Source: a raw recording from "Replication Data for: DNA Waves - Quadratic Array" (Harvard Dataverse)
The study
Cell-free polymer physics, with no cells or enzymes. Solutions of purified, stained DNA are driven by pressure through a square array of fixed micropillars and filmed. DNA length (1 to about 166 kbp), concentration, buffer and pressure vary between recordings.

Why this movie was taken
It is one of a pressure series (100 to 2000 mbar) with 1 kbp DNA at 422 ng/uL in 5x TE with beta-mercaptoethanol (inferred 3%); here the nominal pressure is 300 mbar. When pressure was switched on or off is unknown. Single panel, widefield fluorescence, 10x, mid-array (inferred). Grey is DNA-bound dye (YOYO-1); brightness roughly follows local DNA amount and illumination. Pillars (dark lattice, pitch about 18 um) and walls are dark. About 1.60 um/pixel (inferred). 225 consecutive raw frames, 21.0 ms apart, 19 ms exposure, 27.62 to 32.33 s of a 60 s recording. Contrast is fixed for this movie (gamma 0.8) and not comparable with others. Single molecules are not resolved, flow direction is not recorded, and fluid can pass several pillars between frames. The excerpt was not chosen for what it shows and may be uneventful.

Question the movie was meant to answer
How is DNA of this length distributed in the array at this pressure, and does the distribution change over time?

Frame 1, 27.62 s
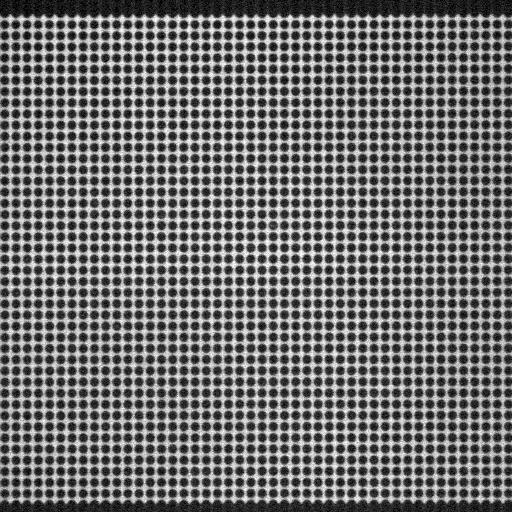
The system is a solution of short, purified DNA driven by pressure through a square forest of fixed pillars. Each 1 kbp molecule is only about 0.34 µm long and, by estimate, coils to a radius of gyration near 0.06 µm, far smaller than the gaps between pillars. Scaling a published overlap concentration for 10 kbp DNA (about 140 µg/mL, falling as length to the power 0.8) [PMC9611613] puts overlap for 1 kbp near 900 ng/µL, so at 422 ng/µL the coils probably do not quite overlap and hardly entangle. Flow squeezing between pillars would shear and stretch them, yet such short chains should recoil within about a millisecond or less, so they probably store little elastic stress. In other work, long DNA at high concentration forms regular waves in square pillar arrays [PMC10893274]. This recording tests whether 1 kbp DNA at nominally 300 mbar does anything similar, or simply follows the liquid.

At this moment the DNA is spread nearly, but not perfectly, evenly. YOYO-1 signal fills the spaces between pillars up to both side walls, with no wave front or depleted zone. A faint streak near mid-channel, about 4% brighter than the rows beside it and some five pillar rows (90 µm) wide, runs the length of the field. Other recordings of this same field show a different streak contrast, so it is probably not illumination alone. One pillar near mid-array is also slightly less dark than its neighbours. One frame cannot show whether, or which way, the liquid is flowing.

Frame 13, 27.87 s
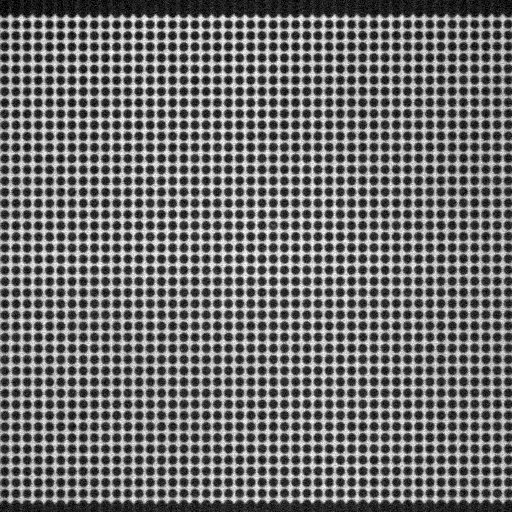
The DNA did not visibly redistribute over this quarter second: YOYO-1 signal fills the gaps up to both walls, the faint mid-channel streak keeps its place and roughly 4% contrast, and no new band, front or depleted zone forms or passes. If the solution is flowing, fluid could have crossed many pillars in this time, so a travelling concentration wave with spacing smaller than the field and contrast above the noise would probably have shown itself. Its absence fits short chains that relax faster than the flow deforms them and so travel with the liquid, each gap losing as much DNA as it gains. A streak lying along the channel is compatible with this, because liquid moving along it would keep replacing like with like. Stationary fluid would look the same, however. The steadiness therefore argues against large-scale travelling DNA waves here, but does not by itself demonstrate flow, and a slower change over seconds remains possible.

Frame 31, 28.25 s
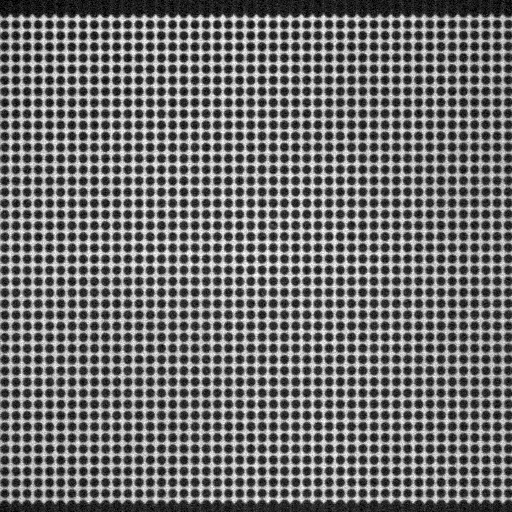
The DNA again did not visibly redistribute. Over these 0.4 s the YOYO-1 signal keeps its nearly even level between the pillars and up to both walls, the faint mid-channel streak stays in place, and the remaining differences between frames are only grain-level flicker with no consistent direction.

The persistence says a little more about why. A 1 kbp coil probably diffuses only a few micrometres in the 0.6 s watched so far, much less than one pillar spacing, so diffusion could not quickly erase bands many pillars wide. The lack of travelling bands therefore more likely means that nothing is gathering the DNA into waves than that waves form and blur away. By the same estimate the streak, some 90 µm wide, would take minutes to fade by diffusion. It could therefore be a leftover of slightly uneven solution from upstream, and need not be gathered here. Signal does not grow around individual pillars, so there is no sign of ongoing trapping, although patterns finer than a gap could be missed. Whether the solution is flowing remains unresolved.

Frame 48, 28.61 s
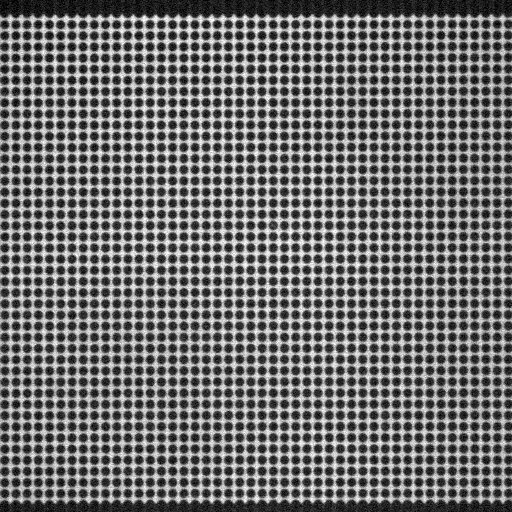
The DNA stayed nearly evenly spread for a further 0.36 s, so about one second has now passed with no new or moving band, front or depleted zone. The faint mid-channel streak keeps its place, and the YOYO-1 signal between pillars and along both walls otherwise differs between frames only by grain-level flicker. This extends the earlier reading, that nothing is gathering these short chains into waves, to slightly slower processes, but not to changes that take many seconds.

The signal also shows no overall dimming, so the stained DNA is not being visibly bleached or lost over this time. Flow would keep replacing illuminated molecules with fresh ones, but a still solution that bleaches slowly would look just as steady over one second, so this does not settle whether the liquid is moving.

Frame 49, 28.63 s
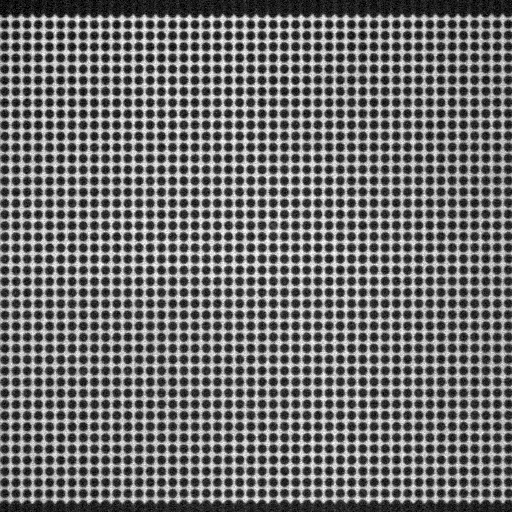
The DNA did not visibly redistribute between these two consecutive frames, 21 ms apart. YOYO-1 signal keeps its level between the pillars, in the faint mid-channel streak and up to both walls, and the differences are only grain-level flicker. By estimate, a 1 kbp coil diffuses only about half a micrometre in this time, though flow could carry it past several pillars. The 19 ms exposure probably also spans many stretch-and-recoil times, so each frame shows a local average and cannot reveal how individual chains deform.

The slightly less dark pillar near the middle of the array keeps its faint signal in both frames: a little DNA could be stuck there, or a pillar defect could let a thin layer of solution over it. Its surroundings show no bright wake or depleted trail, so it does not appear to disturb the DNA distribution around it.

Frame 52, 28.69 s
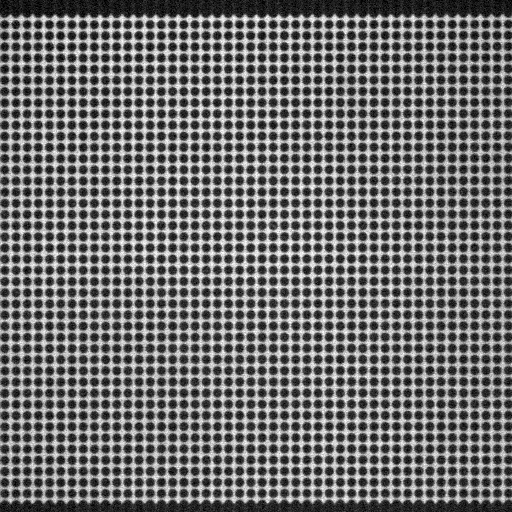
The DNA did not visibly redistribute over these 63 ms. YOYO-1 signal keeps its nearly even level between the pillars, the faint mid-channel streak stays in place, and the differences between frames are grain-level flicker that does not persist or travel. This adds no new evidence for or against flow, and it remains consistent with short chains being carried passively without collecting into waves.

The slightly less dark pillar near the middle of the array keeps its faint extra signal in the same place. That persistence favours something fixed there, such as a pillar defect or a little adsorbed DNA, over a chance fluctuation in one frame. The DNA around it still shows neither build-up nor a depleted trail, so any sticking is probably local and too slight to alter the surrounding solution measurably.

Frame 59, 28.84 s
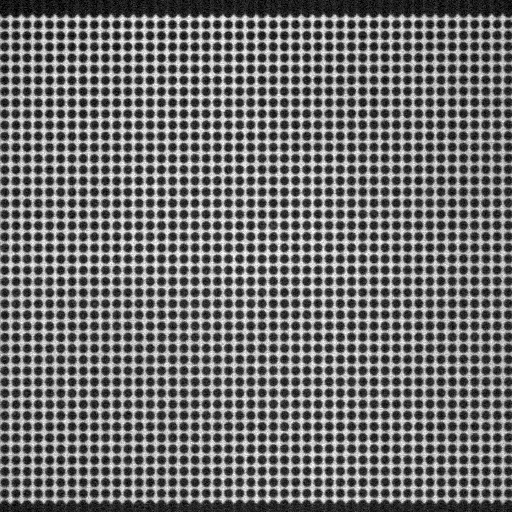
The DNA did not visibly redistribute over these 0.15 s, so its distribution has now stayed steady for about 1.2 s. YOYO-1 signal remains nearly even between the pillars and up to both walls, the mid-channel streak holds its place, and the differences between frames are grain-level flicker that neither persists nor travels. This still fits short chains that follow the liquid without building enough elastic stress to gather, though it does not show that the liquid is moving.

The evidence is stronger against moving or changing patterns than against fixed ones: the streak shows that differences of a few percent can lie steadily along the channel, and a broader fixed gradient could still hide within the gentle shading. The slightly less dark pillar near the middle of the array keeps its faint signal without visible growth, so DNA is not measurably accumulating there. A pillar defect or a small, stable adsorbed patch both remain possible.

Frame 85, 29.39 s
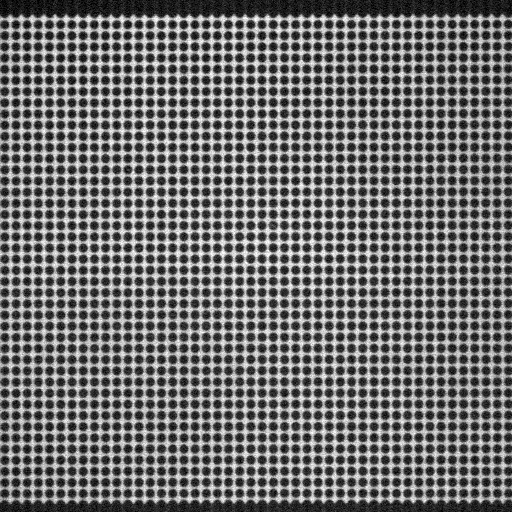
The DNA did not visibly redistribute over this 0.55 s, the longest interval so far, so its distribution has now held for about 1.8 s. YOYO-1 signal stays nearly level between the pillars and up to both side walls, the faint mid-channel streak neither moves sideways nor fades, and even where the frames differ most, the differences are grain-level flicker with no consistent direction.

By estimate, a 1 kbp coil has diffused only some 4 to 6 µm since the start. That could smooth differences within a gap, but not bands spanning many pillars, which is why a streak about five rows wide can persist unaided. The missing travelling bands still point to weak or absent gathering, as expected if these short chains recoil too fast to carry elastic stress from one pillar to the next. Whether liquid is flowing remains undetermined.

The slightly less dark pillar near mid-array keeps its faint signal without growth or a trail, so there is still no measurable capture of DNA there.

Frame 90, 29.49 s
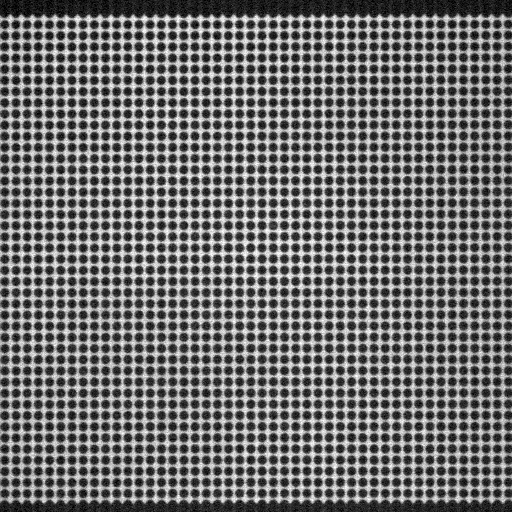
The DNA did not visibly redistribute over these 0.1 s. YOYO-1 signal stays nearly even between the pillars and up to both side walls, the faint mid-channel streak is still in place, and where the frames differ most the change is only grain-level flicker that neither persists nor travels. The distribution has now held for almost 1.9 s, still consistent with short chains that relax too fast to build the elastic stress that might gather them, though stationary liquid remains possible.

The slightly less dark pillar near mid-array shows no clear growth and no trail in the surrounding DNA, so this short interval does not help to separate a pillar defect from a small adsorbed patch.

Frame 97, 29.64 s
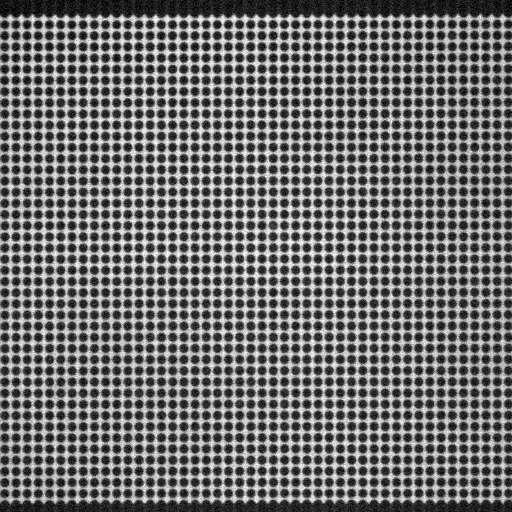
The DNA did not visibly redistribute over these 0.15 s, so its nearly even spread, with the faint mid-channel streak, has now lasted about 2 s. Even where the frames differ most, the differences are grain-level flicker that neither persists nor travels.

One limit applies to waves: if liquid crosses several pillars during one 19 ms exposure, a wave only a few pillars long that moves with it could be smeared into apparent uniformity, so the evidence is strongest against broader or slower bands. A streak lying along the flow would not be smeared in this way. Short-wavelength waves seem unlikely for 1 kbp chains, which probably relax too fast to store the elastic stress needed, but that is an expectation from chain length rather than something these frames show. Whether the liquid is flowing remains unresolved.

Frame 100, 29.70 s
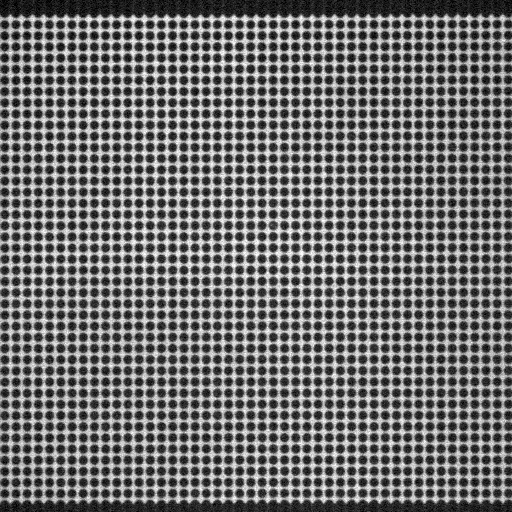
The DNA did not visibly redistribute over these 63 ms, leaving its distribution unchanged for about 2.1 s. YOYO-1 signal keeps its level between the pillars, in the faint mid-channel streak and up to both side walls, and even where the frames differ most, the differences are grain-level flicker that does not persist or travel. This remains consistent with short chains that probably recoil too quickly to store the stress needed to gather them. So brief an interval adds little about slow changes, and it cannot separate DNA carried by flow from DNA in still liquid.

The slightly less dark pillar near mid-array keeps its faint signal in the same place, with no clear growth and no trail in the surrounding DNA, so there is still no measurable capture there.

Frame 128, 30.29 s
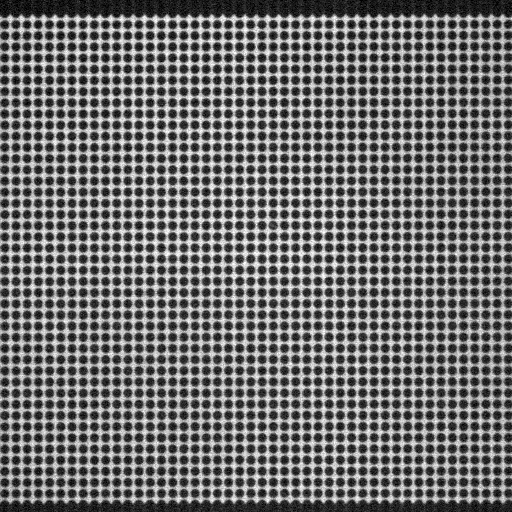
The DNA did not visibly redistribute over this 0.59 s, the longest interval so far, so its distribution has now held for about 2.7 s. YOYO-1 signal shows no new or moving front or band and no overall dimming, the faint mid-channel streak keeps its place, and even where the frames differ most, the changes are grain-level flicker with no consistent direction. This makes gathering that builds over a second or two less likely, but stationary liquid would still look the same.

The gaps beside the side walls are as well filled, to within about 1%, as those a few rows farther in. In other work, flowing DNA can be pushed away from walls [PMC9611613], but for coils well under 0.1 µm in radius any depleted layer would probably be too thin to resolve here, so only broad depletion is argued against. The slightly less dark pillar near mid-array still shows no clear growth or trail.

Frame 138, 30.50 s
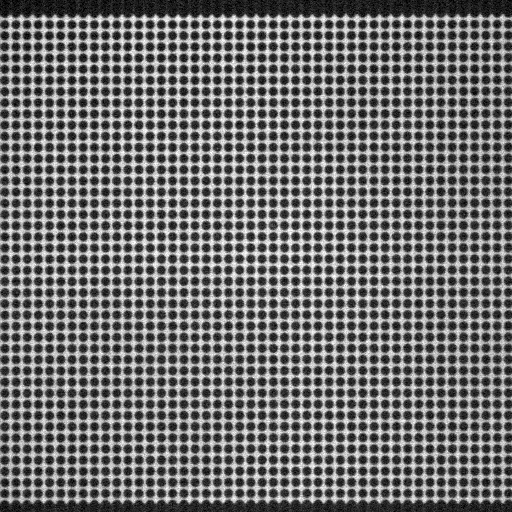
The DNA did not visibly redistribute over this 0.21 s, so its distribution has now held for about 2.9 s. YOYO-1 signal stays nearly level between the pillars, with the faint mid-channel streak in place, and even where the frames differ most, the differences are grain-level flicker that neither persists nor travels.

The gentle fall-off in signal toward one end of the field, about a tenth, holds its place and strength. It is nearly identical in recordings of this same field at other pressures, so it is uneven illumination, not a DNA gradient along the channel. The streak across the channel behaves differently: it is weaker at 100, 200 and 500 mbar and replaced by other bands at 2000 mbar, so at least part of it probably reflects more DNA or more dye in those rows. These short chains still show no sign of being gathered into travelling waves. The slightly less dark pillar near mid-array shows no growth or trail.

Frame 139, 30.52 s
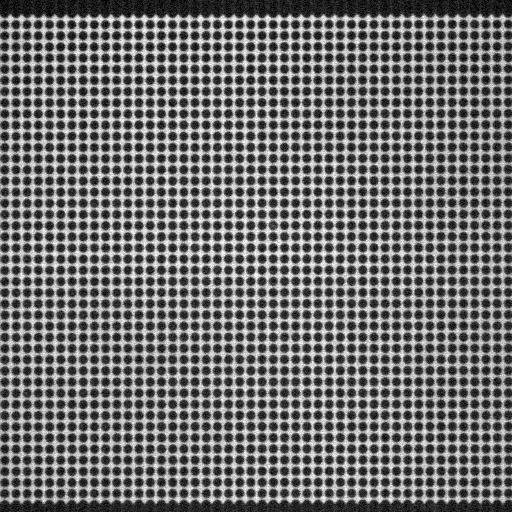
The DNA did not visibly redistribute between these two consecutive frames, 21 ms apart. YOYO-1 signal keeps its level between the pillars, in the faint mid-channel streak and up to both side walls, and even where the frames differ most, the differences are only grain-level flicker. Diffusion could move a 1 kbp coil only about half a micrometre in this time, so any abrupt change on the scale of many pillars would have needed flow to carry it in, and none appears.

So short an interval adds almost nothing about slow gathering, and it cannot separate evenly carried DNA from DNA in still liquid. The steady distribution, now about 2.9 s old, remains what short, fast-relaxing chains would be expected to show. The slightly less dark pillar near mid-array is unchanged.

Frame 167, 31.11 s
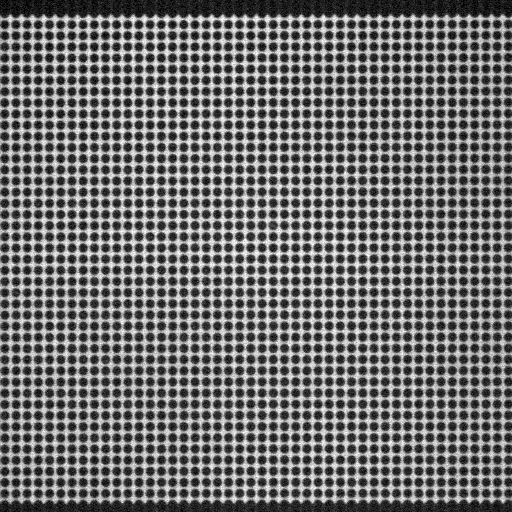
The DNA did not visibly redistribute over this 0.59 s, so its distribution has now held for about 3.5 s. YOYO-1 signal keeps its level between the pillars and along both side walls, the faint mid-channel streak neither shifts nor fades, and even where the frames differ most, the differences are grain-level flicker that neither builds nor travels. Gathering that grows over two or three seconds is now less likely, as expected for chains that probably recoil too fast to store much stress, although still liquid would look the same.

Within the lattice, the narrow gaps between two pillars look about a quarter dimmer than the open pockets between four. The DNA is probably not concentrated in the pockets: optical blur from nearby pillars would dim the narrow gaps, and the ratio is almost the same in recordings from 100 to 500 mbar, whereas a flow effect should change with pressure. By estimate a coil could also diffuse 6 to 8 µm in 3.5 s, enough to even out a gap-sized difference unless flow kept renewing it. The slightly less dark pillar near mid-array shows no growth or trail.

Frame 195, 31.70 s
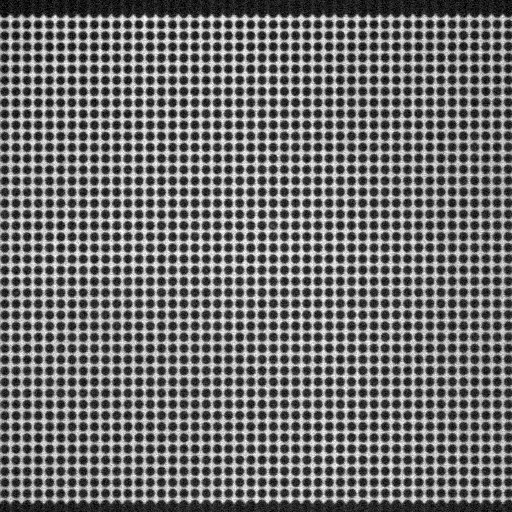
The DNA did not visibly redistribute over this 0.59 s, so its distribution has now held for about 4.1 s. YOYO-1 signal keeps its level between the pillars, in the faint mid-channel streak and up to both side walls, and even where the frames differ most, the differences are grain-level flicker that neither builds nor travels.

The solution also shows no clear bright or depleted side around the pillars: opposite sides match to within about 1%. If flow stretched chains enough for stress to persist downstream, DNA might collect or thin out in the wakes, making one side of each pillar differ from the other. The lack of such asymmetry fits 1 kbp coils that recoil before reaching the next pillar, but features much smaller than a gap would be blurred, and still liquid would look equally symmetric. The slightly less dark pillar near mid-array shows no growth or trail.

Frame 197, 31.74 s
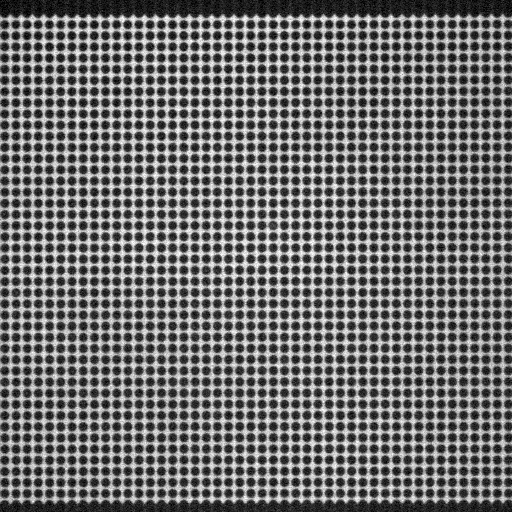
The DNA did not visibly redistribute over these 42 ms, so its distribution has still held for about 4.1 s. YOYO-1 signal keeps its level between the pillars, in the faint mid-channel streak and up to both side walls, and even where the frames differ most, the differences are grain-level flicker that neither persists nor travels.

By estimate, diffusion moves a 1 kbp coil less than a micrometre in this time, so only flow could have brought a different DNA concentration into these gaps, and no such change appears. That fits short, fast-relaxing chains carried steadily with the liquid, but still liquid would look the same, and the interval is too brief to test slow gathering. The slightly less dark pillar near mid-array keeps its faint signal, with no growth or trail.

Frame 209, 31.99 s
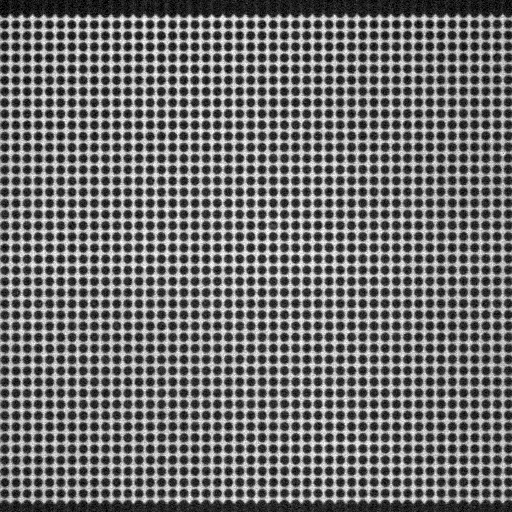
The DNA did not visibly redistribute over this 0.25 s, so its distribution has now held for about 4.4 s. YOYO-1 signal keeps its level between the pillars, in the faint mid-channel streak and up to both side walls, and even where the frames differ most, the differences are grain-level flicker that neither persists nor travels.

If the liquid is flowing, this steadiness suggests that a fairly high mass of DNA is not enough by itself to make travelling waves at this pressure. In related square arrays, λ DNA (48.5 kbp) at 400 µg/mL, about four times its overlap concentration, forms waves, and DNA with a contour length shorter than the row-to-row distance is reported not to [PMC10893274]. At 0.34 µm, 1 kbp chains are some fifty times shorter than the 18 µm pitch and probably below overlap, so they meet neither condition. This movie cannot test that without longer DNA for comparison, and still liquid would look the same. The slightly less dark pillar near mid-array shows no growth or trail.

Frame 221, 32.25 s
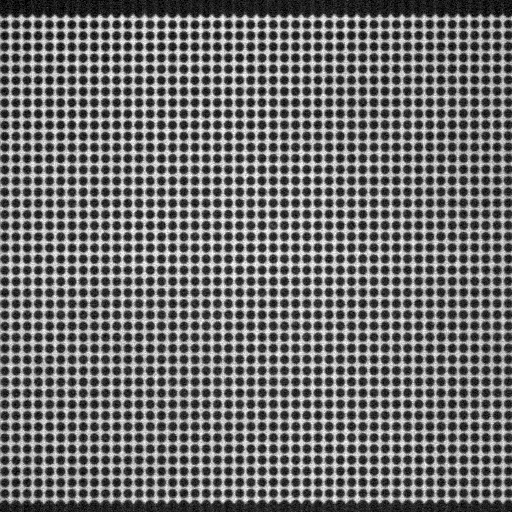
The DNA did not visibly redistribute over this 0.26 s, so its distribution has now held for about 4.6 s. YOYO-1 signal keeps its level between the pillars, in the faint mid-channel streak and up to both side walls, and even where the frames differ most, the differences are grain-level flicker that neither persists nor travels.

For this excerpt, then, 1 kbp DNA shows no resolvable travelling waves or growing trapping at nominally 300 mbar, only a fixed lengthwise streak of a few percent. The likely reason is still that such short chains, probably below overlap, recoil before they can pass stress from one pillar to the next. The streak does not contradict this, since slightly uneven solution carried in from upstream would look the same. How strongly the steadiness counts against slow gathering depends on when pressure was applied: if flow began long before the excerpt, any pattern had far more than 4.6 s to form, and the streak might be one such pattern, whereas in still liquid nothing was being tested. The slightly less dark pillar near mid-array shows no growth or trail.

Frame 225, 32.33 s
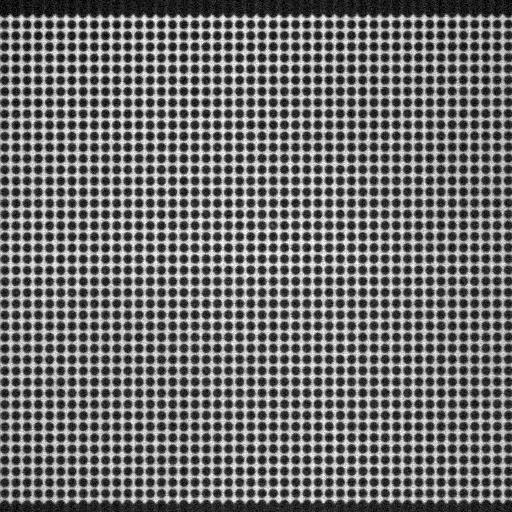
The DNA did not visibly redistribute over these last 84 ms, so its distribution has held for the whole 4.7 s excerpt. YOYO-1 signal keeps its level between the pillars and up to both side walls, and the differences, even where they are largest, are grain-level flicker that neither persists nor travels. The mid-channel streak ends as it began, about 4% brighter than its flanks and in the same pillar rows. The slightly less dark pillar near mid-array ends without growth or a trail, so no DNA capture was detected there.

The answer this excerpt supports is a steady, nearly uniform distribution with a faint fixed streak along the channel and no travelling waves: one about 260 µm long would have been detected at an amplitude of only 0.2%. That is expected if 1 kbp chains recoil too fast to pass elastic stress between pillars. The images do not show whether the liquid moved, so that mechanism remains an inference.

